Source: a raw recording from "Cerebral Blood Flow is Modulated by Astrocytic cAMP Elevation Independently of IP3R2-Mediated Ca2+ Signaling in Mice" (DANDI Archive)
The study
Astrocytes wrap the brain's blood vessels. The authors ask whether raising astrocyte cAMP changes vessel diameter, and whether this needs calcium release through IP3 receptor type 2. bPAC, a bacterial enzyme that makes cAMP under blue light, was expressed in mouse cortical astrocytes by AAV.

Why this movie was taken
It is one of several one-photon recordings of astrocyte calcium with 1 s or 200 ms blue-light pulses. Male C57BL/6j mouse, about 10 weeks, ketamine-xylazine anaesthesia; somatosensory cortex from above. Left: fluorescence of a red astrocytic calcium indicator (560 nm excitation), brighter as calcium rises; vessels are dark, single cells are not resolved. Right: smoothed change from the first 14 s (mid-grey none, white brighter, black dimmer; black to white is -64.4% to +64.4%). A 1 s pulse is expected at about 14 s, but its time is not stored or clearly visible in this file. The clip is an excerpt, 0 to 89.4 s, 150 frames about 0.6 s apart, each averaging three raw frames and reduced from 512 to 340 pixels. Motion and bleaching are uncorrected; blood volume, movement and bleaching also change brightness. No spatial scale is recorded; the picture may be rotated or mirrored.

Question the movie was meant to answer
Does the astrocyte calcium signal change around the expected blue-light pulse, and if so when, where and in which direction?

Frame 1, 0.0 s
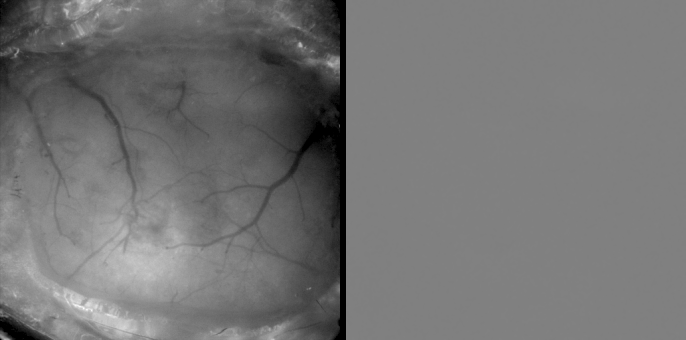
Cortical astrocytes form a continuous mesh through the somatosensory cortex, reaching synapses with fine processes and wrapping vessels with endfeet. Their calcium normally rises when Gq-coupled receptors, such as those for noradrenaline, generate IP3, which opens type 2 IP3 receptors on the endoplasmic reticulum. cAMP is a parallel messenger, normally made by Gs-driven cyclases; here bPAC lets blue light make it directly inside astrocytes, bypassing receptors. The experiment asks whether that cAMP pulse alters astrocyte calcium, which in turn could influence the smooth muscle or pericytes that set vessel diameter.

At present the astrocytes appear to be at rest: the change map is uniformly near zero, so no region departs from its early baseline in this first frame. The indicator glows diffusely, pooling many cells and depths, while branching pial vessels stand out dark because blood lacks indicator and haemoglobin absorbs light. Signal is stronger in cortex beyond the tip of the central large vessel, but this could reflect indicator expression or illumination as readily as higher resting calcium. Ketamine-xylazine is known from other work to suppress spontaneous astrocyte calcium activity, so a quiet baseline is probable before the pulse expected near 14 s.

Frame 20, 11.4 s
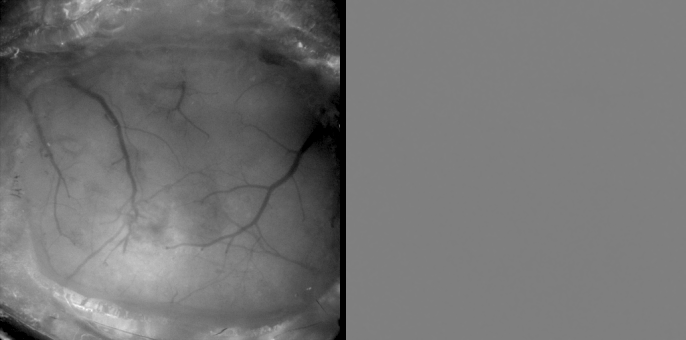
The astrocyte population stays at a steady baseline through these 11 s: no patch of cortex brightens or dims beyond faint flicker, and no wave travels across the tissue. At this pooled scale, calcium release and clearance by pumps appear balanced. Individual astrocytes could still be producing small, unsynchronised signals in their fine processes, which would average out here, and a change of a few percent would barely show on this map. Because the map is referenced to this same period, it shows stability rather than an absolutely low calcium level.

The pial vessels also keep their course and apparent calibre, so no large blood-volume change is distorting the signal. With the pulse expected only near 14 s, bPAC should still be largely inactive and astrocyte cAMP near its resting level, though the file reports neither. This quiet stretch means a later sustained, widespread shift would stand out from ongoing activity.

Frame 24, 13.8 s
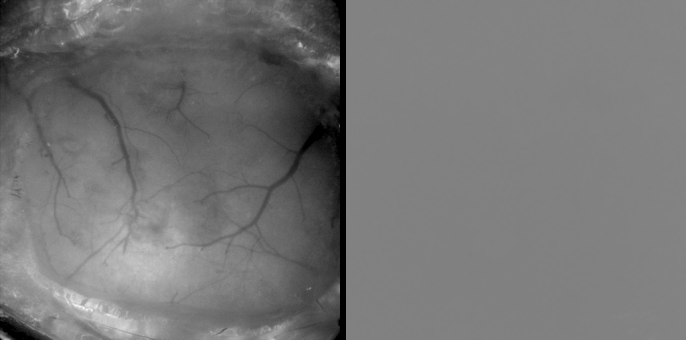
The astrocytes show no clear calcium response yet: through 13.2 s the pooled signal stays at baseline, with no local patch brightening and no wave starting. At 13.8 s the change map lifts very slightly, by perhaps a percent or two, almost evenly and within a single 0.6 s frame. The lift seems to include the margins outside the exposed cortex, where few astrocytes should contribute. Calcium released from stores would be expected to build over several frames and vary with astrocyte density and indicator expression, so this is more probably stray light or extra excitation from the beginning of the blue pulse, and one frame cannot exclude flicker.

If the pulse has begun, bPAC should be starting to convert ATP to cAMP inside the astrocytes, but nothing here reports cAMP. The pial vessels keep their calibre, so no vascular response is visible either. A calcium rise would have to persist and grow once the light is off.

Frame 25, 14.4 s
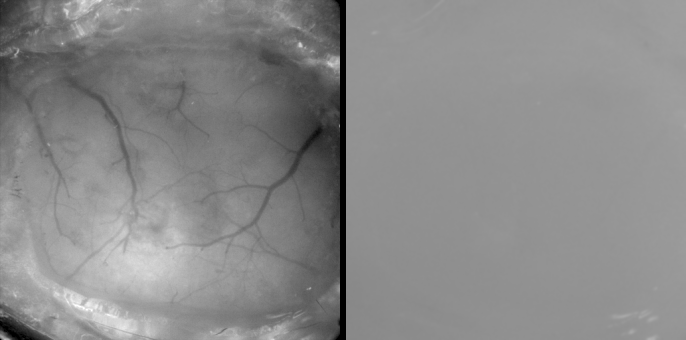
The blue pulse is probably reaching the cortex now, so astrocytic bPAC should be turning ATP into cAMP, but the signal does not yet show a calcium response. Brightness steps up by roughly 10% within one 0.6 s frame, nearly evenly. The blood-filled trunk of the large branching pial vessel at the window's side and the shaded cortex beside it lighten as much as open cortex, and the strongest streaks lie on the reflective margins. Astrocyte calcium release should instead favour indicator-rich cortex, so added or scattered stimulation light explains this pattern better. It strengthens the earlier reading that the slight lift at 13.8 s was the pulse beginning, although a small calcium rise could be hidden underneath.

The vessels show no clear change in calibre. In oocyte extracts, bPAC's activity decays in the dark with a time constant near 10 s (PMC8522238), so cAMP probably continues to accumulate after a 1 s pulse. Any calcium effect should therefore outlast the light.

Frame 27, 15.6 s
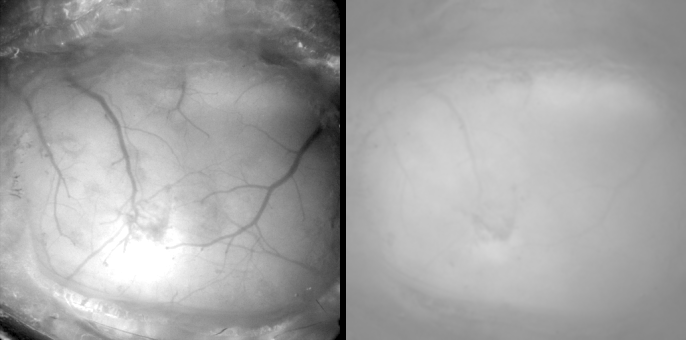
The cortical astrocytes now appear to raise their calcium together. Around the central vessel the signal climbs from a near-even lift of about 10% to roughly 30-40% above baseline, mostly between 15.0 and 15.6 s; cortex around the branching vessel reaches only 22-24%. A faint start shows at 15.0 s, when cortex near the central vessel brightens a little while the margins already dim. Unlike the earlier lift, this rise follows tissue: it is strong in cortex on both sides of the central vessel and in a patch near the far edge, weaker over blood-filled trunks and weakest at the margins. The marginal reflections that accompanied the pulse have gone from the change map, so the light has probably ended while the signal grows.

No wave front is visible, as expected if bPAC acts in many cells at once. cAMP could promote store release through PKA or Epac, perhaps involving IP3 receptors, but this movie cannot identify the route. Blue light also photoactivates some red indicators, in R-GECO1 with a half-life under 1 s (PMC3586699), so persistence still matters. The vessels show no clear calibre change.

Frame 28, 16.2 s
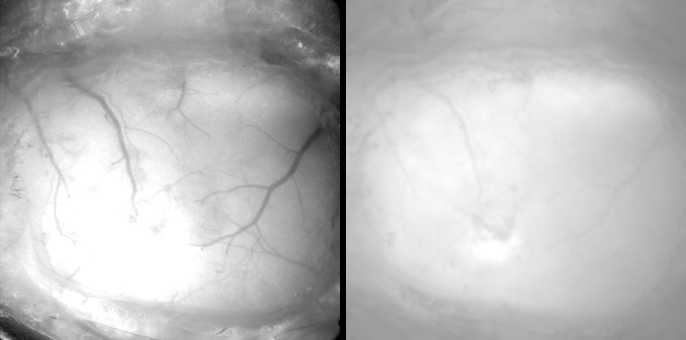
The astrocytes' calcium rise is still building quickly: over much of the exposed cortex the signal climbs from about 35% to roughly 50-60% above baseline in one 0.6 s step. Cortex on both sides of the central vessel and the patch near the far edge still lead, while cortex around the branching vessel reaches only 35-38% and lags by a fraction of a second. The area just beyond the central vessel's tip reaches the top of the scale, so its true peak is hidden. The cells brighten almost together without a travelling front, which fits many astrocytes making cAMP at once better than a signal passed from cell to cell. Release from stores is probably outpacing clearance by pumps, though the source is not visible.

If the blue light has ended, as the missing marginal reflections suggest, this growth argues against indicator photoactivation, which should fade. The margins also lift, probably from scattered fluorescence. The central vessel's tip disappears into the glare of bright tissue, which is not evidence of constriction; the vessels still visible keep their calibre.

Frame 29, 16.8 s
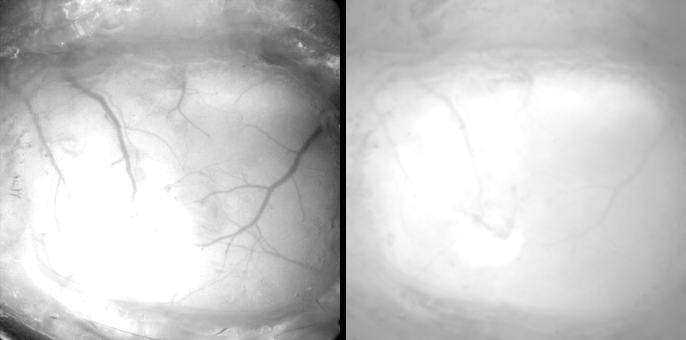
The astrocytes are still raising calcium about 2 to 3 s after the probable pulse onset, but the climb is slowing. The cortex flanking the central vessel reaches the map's 64% ceiling; where its fluorescence is not itself saturated, it stands near 64-67%, so little is hidden there. The patch near the far edge averages about 56%. In cortex around the branching vessel, well below the limit, the gain falls from about 13 to 5 percentage points per 0.6 s. Only just beyond the central vessel's tip are both signals clipped, so any early peak there is unreadable.

A short delay followed by a steep, shared climb fits cAMP first engaging an effector, then calcium amplifying its own release through IP3 receptors. That is a guess: calcium entry could contribute, and nothing here separates the sources. The regional difference could come from bPAC or indicator expression, or from light delivery.

The vessels have not visibly responded. Fine branches fade into the surrounding glare, while the larger trunks keep their calibre, so a blood-volume change is unlikely to explain the rise.

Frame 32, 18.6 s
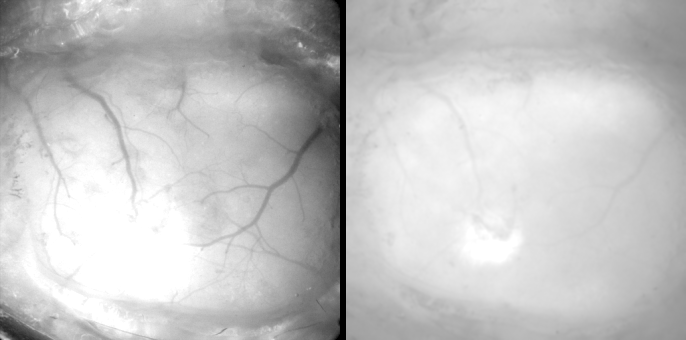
The astrocytes' calcium response has passed its crest and is starting to fall. The signal holds near its maximum from 16.8 to 17.4 s, then eases by 18.0 s and further by 18.6 s. The cortex flanking the central vessel drops below the map's ceiling, to about 56% above baseline, while cortex around the branching vessel slips less, from about 41-46% to 38-42%. Only the patch beyond the vessel's tip stays at the ceiling, and it shrinks inward at its edge; its own peak remains unreadable. The slowing seen at 16.8 s is thus confirmed.

The decline is slower than the climb and shared across the cortex, so clearance has probably overtaken release: pumps such as SERCA recover calcium as high calcium or partly emptied stores limit IP3 receptors. If bPAC's activity outlasts the light, as reported elsewhere, cAMP may still be high, which would make calcium release self-limiting. Slow indicator unbinding could also stretch the fall.

Fine branches near the central vessel reappear as the glare recedes, which is not dilation; the main trunks show no clear calibre change.

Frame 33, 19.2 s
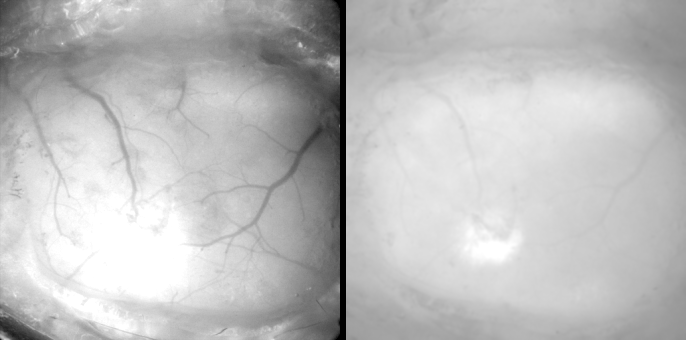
The astrocytes are clearing calcium faster than they release it, and the fall continues across the exposed cortex. The tissue flanking the central vessel loses about 6 percentage points in this 0.6 s step, to roughly 50% above baseline. Cortex around the branching vessel slips by about 3, to 35-39%. Because all regions decline together, with no retreating front, recovery probably happens in each cell through SERCA and plasma-membrane pumps, as release channels close.

The patch beyond the vessel's tip still holds a core at the map's ceiling, but that core is less than half its size one step earlier and its edges now grade into the surrounding cortex. These astrocytes are therefore probably recovering too, from a higher fractional peak; whether they responded more strongly or simply express more bPAC or indicator cannot be told here.

The signal remains far above baseline several seconds after the probable pulse, which supports a cellular response over direct light contamination. The main pial trunks show no clear calibre change.

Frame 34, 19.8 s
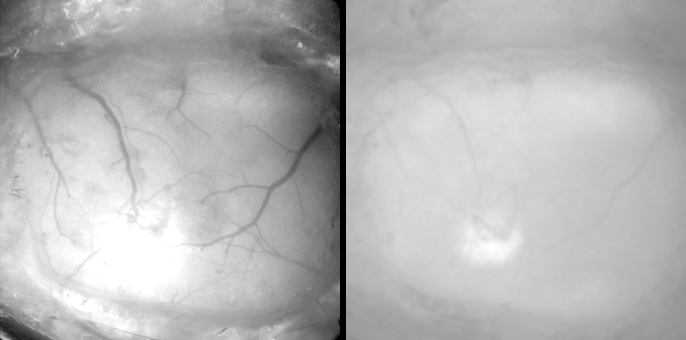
The astrocytes keep lowering their calcium at about the same pace. The cortex flanking the central vessel drops roughly another 5-6 percentage points, to about 45% above baseline, and cortex around the branching vessel slips to 31-35%. The patch beyond the vessel's tip now holds only a small, broken core near the ceiling, so its cells are following the same course from a higher level.

Blood could contribute: haemoglobin absorbs strongly near 560 nm, so swelling of unresolved microvessels would also dim the tissue. In naive mice under ketamine-xylazine, blue light by itself dilates arterioles (PMC5290324), so this is a real alternative. The resolved pial trunks show no clear widening, however, and bleaching would be unlikely to start so abruptly after a stable baseline. Clearance of calcium therefore remains the better explanation. The fine branches emerging around the vessel's tip reflect receding glare from the tissue, not newly dilated vessels.

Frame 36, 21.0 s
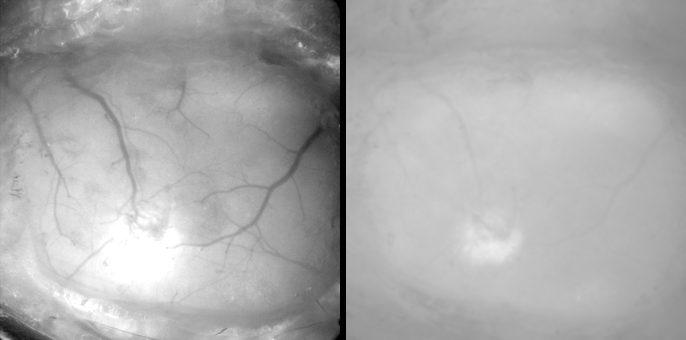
The astrocytes are still clearing calcium, but the fall is easing. Over these 1.2 s, the cortex flanking the central vessel slips from about 45% to 37% above baseline, and cortex around the branching vessel to 26-29%. That is about 4 percentage points per 0.6 s beside the central vessel, against nearly 6 earlier. This would fit pumps working more slowly as calcium drops, or some continuing release driven by cAMP. The curve alone cannot separate these, and slow indicator unbinding remains possible.

The patch beyond the vessel's tip also fades, from about 58% to 50%, with none of its core left at the ceiling, yet it stays well above its surroundings in the same place. Its cells therefore keep a larger fractional signal without visibly recruiting neighbours, which again argues against a spreading wave.

More fine branches show against the dimming tissue, while the pial trunks show no clear calibre change; small changes in arterioles or capillaries would escape this view.

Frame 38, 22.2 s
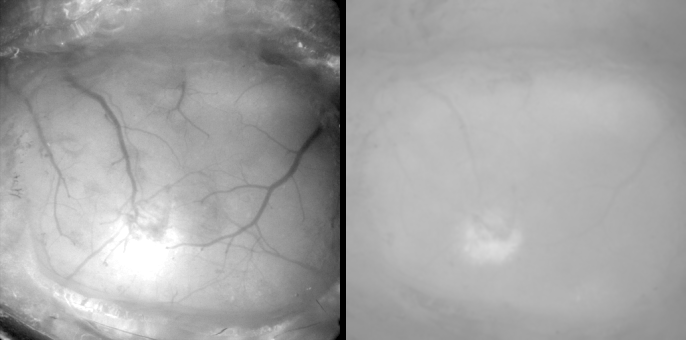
The astrocytes continue to clear calcium, and the recovery is now clearly slower than at its start. Over these 1.2 s the cortex flanking the central vessel slips from about 37% to 31% above baseline, and cortex around the branching vessel to 22-25%. That is about 3 percentage points per 0.6 s beside the central vessel, half the pace seen near 19 s, so the easing is confirmed. A decelerating fall is what pumps would produce as the calcium available to them drops; a small, continuing cAMP-driven release could flatten it further, but only a lasting plateau would point to that.

The cells in the patch beyond the vessel's tip dim too, to about 42%, and remain well above their neighbours without expanding, so their larger signal probably reflects local reporter, bPAC or light differences. Thin vessels reappear at the edge of this patch as its glare shrinks. The pial trunks show no clear calibre change.

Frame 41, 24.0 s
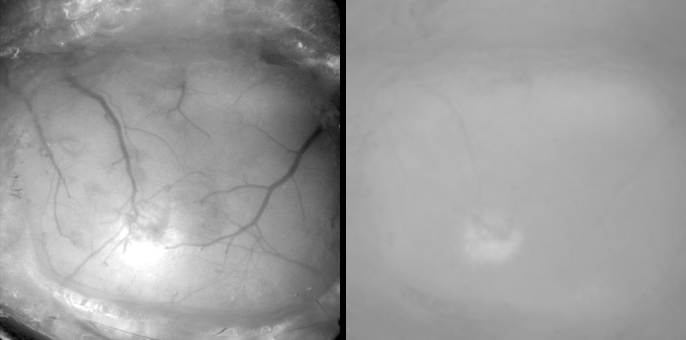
The astrocytes are still lowering calcium, and each step is now smaller. Over 1.8 s the cortex flanking the central vessel slips from about 31% to 26% above baseline, and cortex around the branching vessel to 18-20%, or about 1.5 percentage points per 0.6 s. There is no plateau and no second rise, so any cAMP-driven release that continues is too weak to balance the pumps. Whether cAMP itself is falling remains unseen.

The cells beyond the vessel's tip dim in the same place to about 34% and stay above their neighbours. Their fixed position beside blotchy tissue where small vessels converge might mark an AAV injection site with dense bPAC and indicator, but this is a guess.

The pial trunks keep their calibre. The branching trunk's faint outline in the change map fades as the tissue around it recovers, giving no sign of progressive widening.

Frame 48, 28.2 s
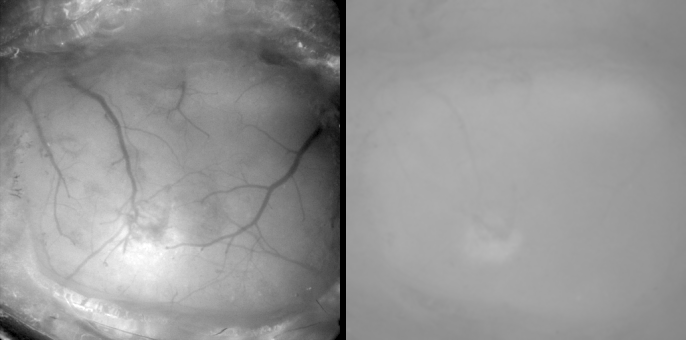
The astrocytes' recovery bends sharply here: the fast fall ends near 25 s and a slow phase begins. Over 4.2 s the cortex flanking the central vessel falls from about 26% to 22% above baseline, but half of that is lost by 25.2 s; from then to 27.6 s it slips only about 0.3 percentage points per 0.6 s. Cortex around the branching vessel falls to 14-15%. Entry or release has therefore probably come close to matching removal at a raised calcium level, as low-level release sustained by cAMP would do. Slow indicator unbinding or a lasting fall in microvessel blood, which would unshade the tissue, could give the same shoulder.

The cells beyond the vessel's tip still lose signal faster than their neighbours, from about 34% to 26%, so the gap between them narrows. A larger response decaying at a similar fractional rate would do this, so these cells probably share the same recovery process rather than holding a separate, prolonged calcium source. Their crescent stays in place.

The pial trunks show no clear calibre change, so no delayed vascular response is visible here.

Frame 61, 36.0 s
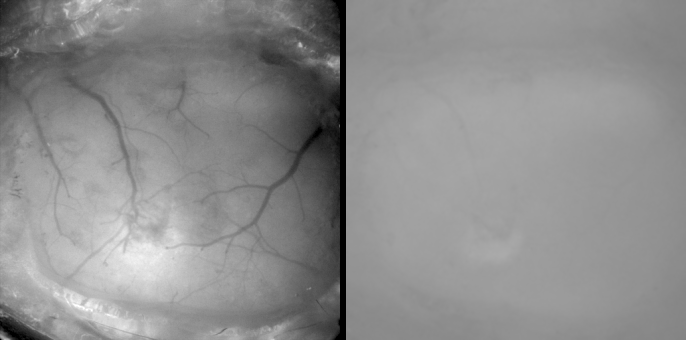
The astrocytes are in the slow phase: the signal still falls, but removal only slightly exceeds whatever keeps calcium up. Over 7.8 s the cortex flanking the central vessel eases from about 22% to 18% above baseline, and cortex around the branching vessel from 14-15% to 11-12%, only about 0.3 percentage points per 0.6 s. About 22 s after the probable pulse, such a lasting residue would fit low-level release supported by lingering cAMP. It is not a plateau, though, and reduced microvessel blood volume could also brighten tissue by lowering absorption. The margins remain lifted by 5-11%, so part of the residue may be scattered light.

The cells beyond the vessel's tip fall fastest, from about 26% to 19%, without moving or spreading. Their excess over tissue flanking the central vessel has shrunk to a point or two, which supports a shared recovery from a larger response. The pial trunks show no clear calibre change.

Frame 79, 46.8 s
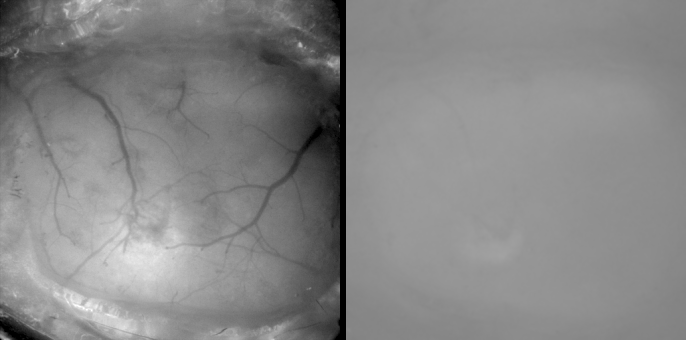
The astrocytes have not settled: the raised signal keeps draining at a nearly constant, slow rate. Over 10.8 s the cortex flanking the central vessel eases from about 18% to 13% above baseline, and cortex around the branching vessel to about 8%, still close to 0.3 percentage points per 0.6 s. A simple pump-driven return should flatten as calcium nears rest, so this almost straight decline suggests something else is slowly winding down. No patch rises again, so the response remains one shared transient.

bPAC activity decays in the dark with a time constant near 10 s in oocyte extracts (PMC8522238). About 32 s after the probable pulse, new synthesis should therefore be low, and phosphodiesterases are probably breaking down the remaining cAMP. Lingering effects of cAMP could sustain the residue, and so could reduced blood absorption. Indicator photoactivation is unlikely if this reporter behaves like R-GECO1, whose photoactivated state halves in under 1 s (PMC3586699).

The cells beyond the central vessel's tip fall to about 15% in the same crescent, only slightly above their neighbours. The pial trunks show no clear calibre change.

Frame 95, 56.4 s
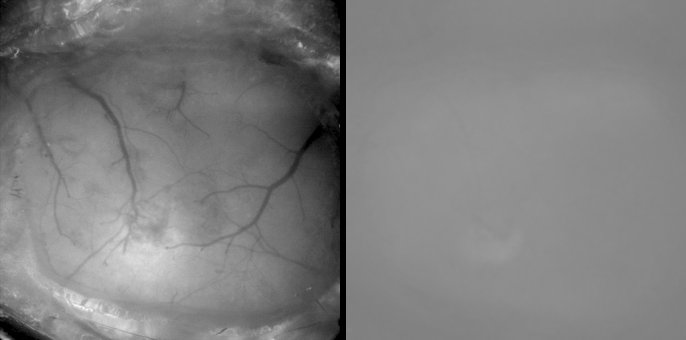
The astrocytes are still easing toward their resting calcium at the same slow, nearly constant rate. Over 9.6 s the cortex flanking the central vessel drifts from about 13% to 9% above baseline, and cortex around the branching vessel to 5-6%, with no second rise. Removal probably still slightly exceeds a small remaining entry or release, as phosphodiesterases remove what is left of the cAMP; neither process is measured here.

The margins outside the exposed cortex dim too, the broad margin at the far edge from about 7% to 3%. Less scattered fluorescence from recovering astrocytes would do this, but so would bleaching or more light-absorbing blood, so not all of this late drift need be calcium clearance.

The cells beyond the central vessel's tip keep their crescent at roughly 11%, within about 2 points of the tissue flanking the central vessel, consistent with the shared recovery. The pial trunks show no clear calibre change more than 40 s after the probable pulse.

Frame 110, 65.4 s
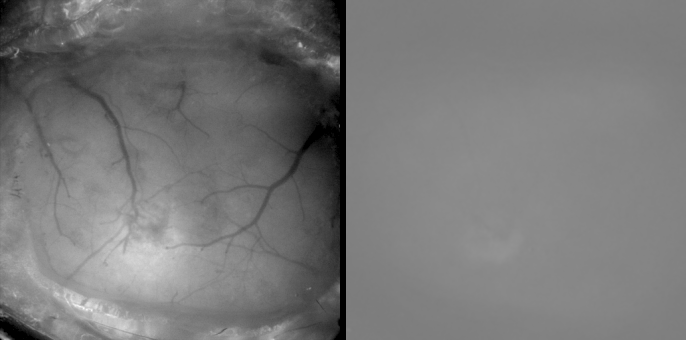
The astrocytes' residual signal is still draining, and near the central vessel the loss does not slow but quickens slightly. Over 9 s the cortex on the side of that vessel away from the branching vessel loses about 5 percentage points, to 4% above baseline, and the near side about 4, to 5%. Cortex around the branching vessel loses only 2, to about 3%, so the regions that responded most now converge on those that responded least. A pump simply approaching rest should slow down, so a sustaining influence is probably being withdrawn: lingering cAMP effects may be ending, or more blood may be entering the tissue and absorbing light.

Uniform bleaching would take a similar fraction everywhere and fits this uneven loss poorly, although it may contribute. The margins have reached their early baseline.

The crescent beyond the central vessel's tip remains in place at about 8%. It stands out a little more than before because its surroundings fell faster, so these cells may be the slowest to recover. The pial trunks show no clear calibre change about 50 s after the probable pulse.

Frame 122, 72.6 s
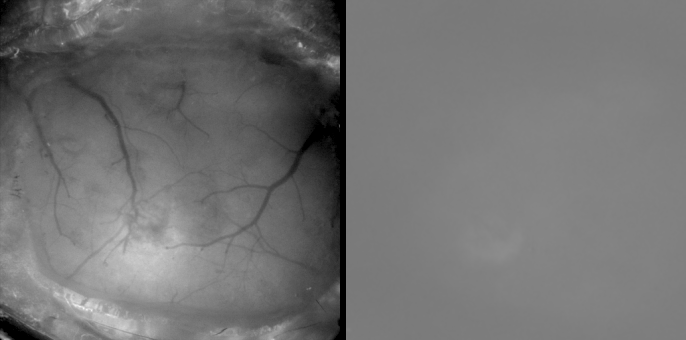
The astrocytes' pooled signal now crosses its starting level, and it does so unevenly. Over 7.2 s the cortex on the side of the central vessel away from the branching vessel loses another 5 percentage points, to about 1% below baseline, and the outer cortex beyond it reaches about 2% below. The tissue between the two large vessels is still 1-2% above. The strongly responding side is thus the first cortex to go under, and no second release event follows.

Pumps that keep running after release channels close could cause such a dip. More blood in unresolved microvessels would also dim the tissue, and in naive mice under ketamine-xylazine blue light alone can dilate arterioles (PMC5290324), though that response is far quicker than this. The margins sit 1-3% below their own early baseline, so bleaching or weaker excitation may add an offset, and full recovery cannot be claimed from brightness alone.

The crescent beyond the central vessel's tip persists in place at about 5%, the last tissue clearly above baseline. The pial trunks show no clear calibre change.

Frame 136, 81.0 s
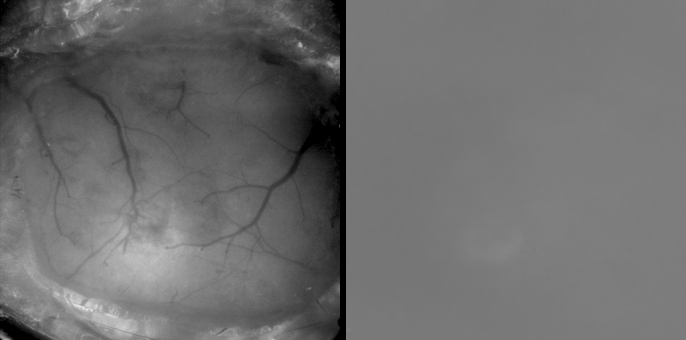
The astrocytes show no new calcium event, and the pooled signal has slipped below its early baseline. Over these 8.4 s the cortex on the strongly responding side of the central vessel falls to about 5% under, the near side to about 3% under, and cortex around the branching vessel to about 1% under. The dip is therefore deepest in some of the tissue that responded most. That suits a response-linked cause, either pumps drawing calcium below rest after release channels closed or more blood absorbing light, better than uniform bleaching. The margins are 2-4% below baseline as well, so an offset from bleaching or weaker excitation is not excluded, and resting calcium cannot be located to within a few percent.

The cells beyond the central vessel's tip have only just returned to baseline, with a core a percent or two above it, and so still stand out from their depressed surroundings. Their place is fixed, which fits slower local recovery from the largest response.

The pial trunks show no clear calibre change, so no late vascular response is visible at this resolution.

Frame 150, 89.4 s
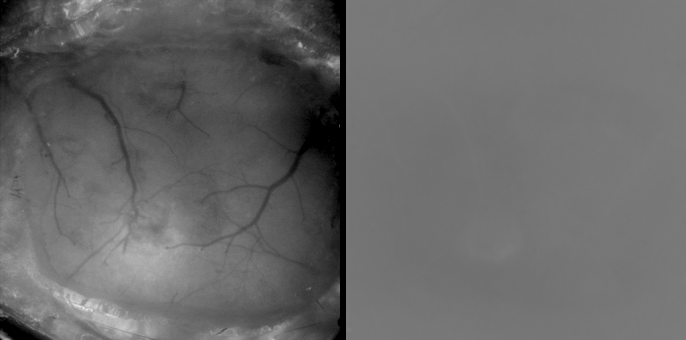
The astrocytes produce no new calcium event, and the pooled signal ends below its early baseline: by about 7% beside the central vessel and 4% around the branching vessel. The crescent beyond the vessel's tip has now gone under too, by about 5%, and looks brighter only because its surroundings are lower. The margins are 3-6% under, so bleaching may contribute, but the uneven depth also allows a calcium undershoot or extra blood.

A thin line slightly brighter than its surroundings now follows the central pial vessel. The blood-filled vessel took part less in the rise, when it stood out darker, and now takes part less in the dip. Its calibre stays within about 2% of the start and the tissue has not shifted, so this is not evidence of constriction.

Overall, astrocyte calcium rises from about 15 s across the exposed cortex, most strongly near the central vessel's tip, crests near 17 s, falls fast until about 25 s and then slowly. This fits bPAC-made cAMP triggering calcium release, but without a light-only control or IP3R2 knockout, neither the cAMP dependence nor the source is established here.

